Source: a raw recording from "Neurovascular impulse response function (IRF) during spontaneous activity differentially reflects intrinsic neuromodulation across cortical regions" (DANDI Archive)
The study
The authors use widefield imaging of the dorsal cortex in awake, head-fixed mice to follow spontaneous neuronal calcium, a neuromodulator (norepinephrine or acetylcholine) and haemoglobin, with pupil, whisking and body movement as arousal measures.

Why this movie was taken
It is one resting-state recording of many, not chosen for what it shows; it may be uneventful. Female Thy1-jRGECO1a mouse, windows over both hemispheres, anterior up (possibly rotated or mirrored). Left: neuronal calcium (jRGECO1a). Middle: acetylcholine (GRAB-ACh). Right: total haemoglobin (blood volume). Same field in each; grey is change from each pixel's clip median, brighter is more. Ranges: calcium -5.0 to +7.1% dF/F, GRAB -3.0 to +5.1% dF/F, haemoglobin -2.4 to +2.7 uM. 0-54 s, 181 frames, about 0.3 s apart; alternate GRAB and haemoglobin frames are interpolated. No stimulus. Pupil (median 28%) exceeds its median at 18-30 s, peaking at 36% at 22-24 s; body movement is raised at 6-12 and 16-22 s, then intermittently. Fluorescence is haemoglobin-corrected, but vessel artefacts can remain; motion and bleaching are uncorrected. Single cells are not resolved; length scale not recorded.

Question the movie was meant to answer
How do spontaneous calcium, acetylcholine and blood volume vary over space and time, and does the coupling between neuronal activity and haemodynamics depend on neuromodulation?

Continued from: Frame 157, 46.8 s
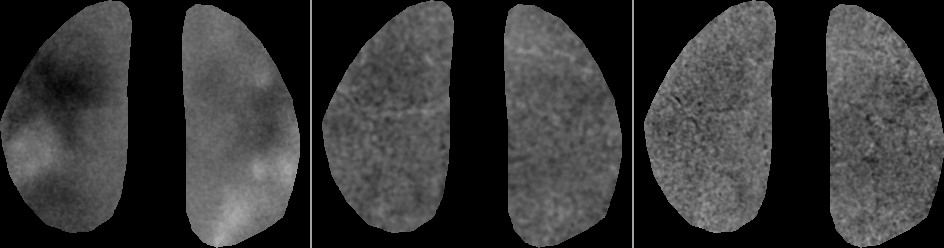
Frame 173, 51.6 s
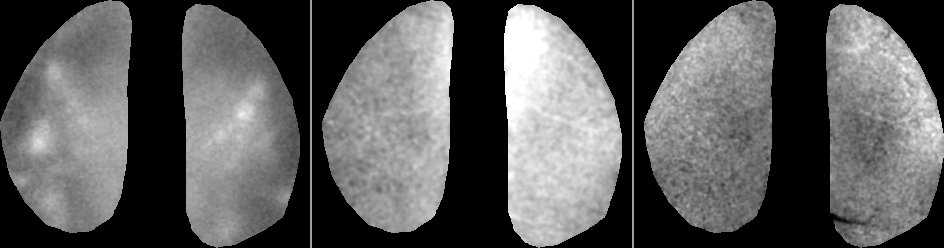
Sensorimotor cortex passes from fast lateral bursts to medial activity again, as the strongest body movement of the clip so far coincides with a sharp acetylcholine rise. Anterolateral neurons, probably orofacial motor, fire bilaterally at 47.4–47.7 s over a lateral somatosensory trough. By 48.3 s that trough deepens on one side while lateral neurons opposite activate. Anterolateral neurons fire again at 48.6 s, pair with far lateral foci at 49.2 s, give way to far lateral bursts at 50.1–50.7 s, and return at 51.0 s, so the two areas fire sometimes apart and sometimes together. By 51.6 s these subside, and neurons are active across central and medial cortex, with compact foci along a matching oblique strip in each hemisphere, suggesting shared drive.

GRAB-ACh is low through the lateral bursts, then jumps everywhere between 51.0 and 51.6 s, the largest 0.6 s step so far although not a higher overall peak than at 18 s, most in medial frontal cortex of the usual hemisphere. Haemoglobin rises only laterally and frontally, so real release is likely, and its pairing with medial activity recurs (35.7, 45.6 s). The frontolateral GRAB patches at 49.2 s copy haemoglobin and are probably residual.

Frontolateral blood volume peaks at 49.2 s, 0.6–1.8 s after the anterolateral bursts, and one far lateral edge is raised at 51.6 s, about a second after its burst, both fitting delayed dilation. The dark posterior vessel suggests motion.

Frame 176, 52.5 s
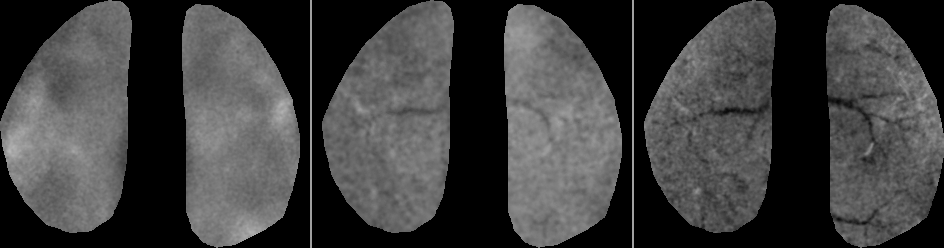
Excitatory neurons carry the sensorimotor burst toward the midline, then it collapses as acetylcholine falls. The oblique strips persist to 51.9 s. By 52.2 s the lateral foci of one hemisphere give way to broad central-medial activity above a posterolateral trough; opposite, neurons nearer the midline peak and a posterior, probably visual, focus appears. Within 0.3 s the medial burst falls from about 3–4% to about 1% or less on both sides, leaving only weak far lateral activity, probably orofacial, a little broader in the first hemisphere. Shared loss of drive or recruited inhibition could end it, and movement is no longer raised.

GRAB-ACh declines steadily from 51.6 s, lingering in medial frontal cortex of the usual hemisphere, consistent with stopped release and clearance by cholinesterase. Medial calcium is still at its peak at 52.2 s, when GRAB-ACh has halved, so acetylcholine level does not set the size of the calcium burst from moment to moment.

Central tissue shows no filling by 52.5 s, and blood volume drops widely, opposing or preceding local dilation. Large vessels darken on both sides, also in GRAB, beside a bright segment, suggesting motion or venous emptying.

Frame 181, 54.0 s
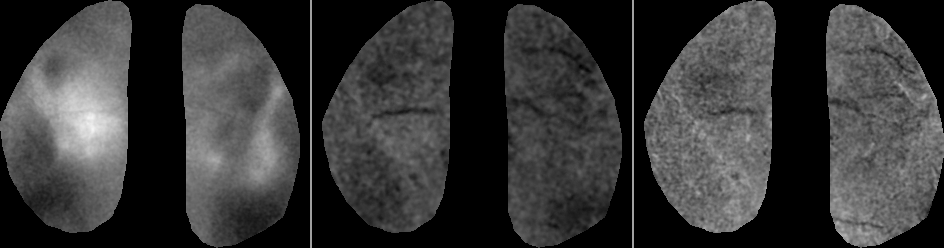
Excitatory neurons pass through frontolateral silence into a large, mostly one-sided medial burst while acetylcholine is low. Frontolateral cortex falls quiet in one hemisphere at 52.8 s and more deeply opposite at 53.1 s. A weak central band appears at 53.4 s, fades by 53.7 s, then within 0.3 s central-medial neurons, probably in limb and trunk sensorimotor cortex, rise to about 4% on one side at 54.0 s. Opposite, only an oblique lateral strip and a small central focus fire, while posterior, probably visual, cortex is suppressed on both sides. Callosal coupling therefore permits strong asymmetry; rebound or one-sided input could start the burst. Unlike the earlier bilateral medial bursts, it comes without raised average movement.

GRAB-ACh falls to a broad low by 53.4 s and is still low at 54.0 s. A one-sided medial burst can therefore at least begin without raised acetylcholine, but this is its first frame, so a later rise cannot be excluded.

Blood volume recovers broadly from 53.4 s without favouring central or medial tissue, so it is better read as a global swing than as a response to the 52.2 s medial burst, and frontal tissue stays low. The clip ends before the final burst's response.

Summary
The resting cortex alternates between two regimes. While the mouse is still, anterolateral and lateral areas, probably orofacial and whisker cortex, flicker within a fraction of a second, often differently on the two sides (3.6, 23.4, 48.3 s). When it moves or whisks, central and medial sensorimotor neurons burst together in both hemispheres and acetylcholine rises across the cortex (7.8, 12.0, 17.4–18.6, 20.4–21.6, 27.6, 31.2, 35.7, 40.2, 45.6, 51.6 s). Medial bursts often follow lateral activity. Deep, mostly shared quiet came at 11.4 s, and a one-sided medial burst without raised movement or acetylcholine began in the last frame (54.0 s).

Acetylcholine was lowest near 24.6, 34.8, 42.6 and 53.4 s. It followed medial activity and whisking more than pupil size, as cholinergic axons elsewhere follow facial movement within 100–200 ms (PMC10238096). Blood volume filled active territory about 1–1.5 s after several bursts (9.0, 19.2, 25.8 s), on top of cortex-wide swings (13.8, 28.8, 52.8 s).

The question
Partly. Calcium varies fastest and in the smallest patches. Acetylcholine varies broadly, most in medial frontal cortex, with one hemisphere always larger, perhaps from sensor expression. Blood volume is a sum of two parts, as described in visual cortex (PMC4922613). After the cortex-wide mean is removed from both signals, local blood volume follows local calcium best at 1.2 s (r = 0.39 over the whole cortex; at most 0.12 after time-shifting). The shared part instead tends to fall about 1.5 s after calcium and acetylcholine rise (r about −0.35), which hides local filling in the raw signal (r at most about 0.1 on average).

No consistent dependence of coupling on acetylcholine appears. The local vascular gain was equal with acetylcholine high or low (0.39 µM per % calcium both ways), the spatial match was slightly weaker when high (r 0.59 against 0.66), and in another recording from this mouse both were higher with high acetylcholine. Movement accompanies nearly every acetylcholine rise, so the two cannot be separated here, and filling was absent after the 45.6 and 52.2 s bursts. Norepinephrine was not measured. Regression across many recordings, with movement as a covariate, is needed.

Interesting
1. Medial calcium and acetylcholine rise and fall together (r about 0.78, no lag at 0.3–0.6 s sampling), and both follow whisking (r = 0.82 over 2 s means), while anterolateral and lateral calcium hardly relate to acetylcholine (r about 0.1–0.25). Another recording from this mouse shows the same order, more weakly (0.44 against 0.26). Fidgets are known drivers of ongoing neural and vascular signals (PMC8802326), so movement probably recruits both. Association secure, cause a guess. Test by aligning to video-scored movements and silencing basal forebrain neurons.

2. Anterolateral and lateral cortex sometimes switch within 0.3 s (41.4, 42.0, 46.8 s), but over the clip they are weakly positively related (r = 0.21 and 0.35) and are more often high or low together than opposite. Lateral cortex instead fires with a small medial frontal focus (13.8, 26.7 s), probably whisker sensory and motor cortex. Simple mutual inhibition is therefore not supported; separate face and whisker inputs fit better. Test with face video and whisker trimming.

3. Midline tissue and large vessels darken abruptly during many movement bursts (7.8, 31.2, 35.4, 45.6 s), but not at 12.0 or 40.2 s. Body movement might shift the brain or empty veins, masking local dilation. The association is moderately sure, its cause uncertain. Test with image registration, a non-binding GRAB mutant and direct vessel-diameter imaging.

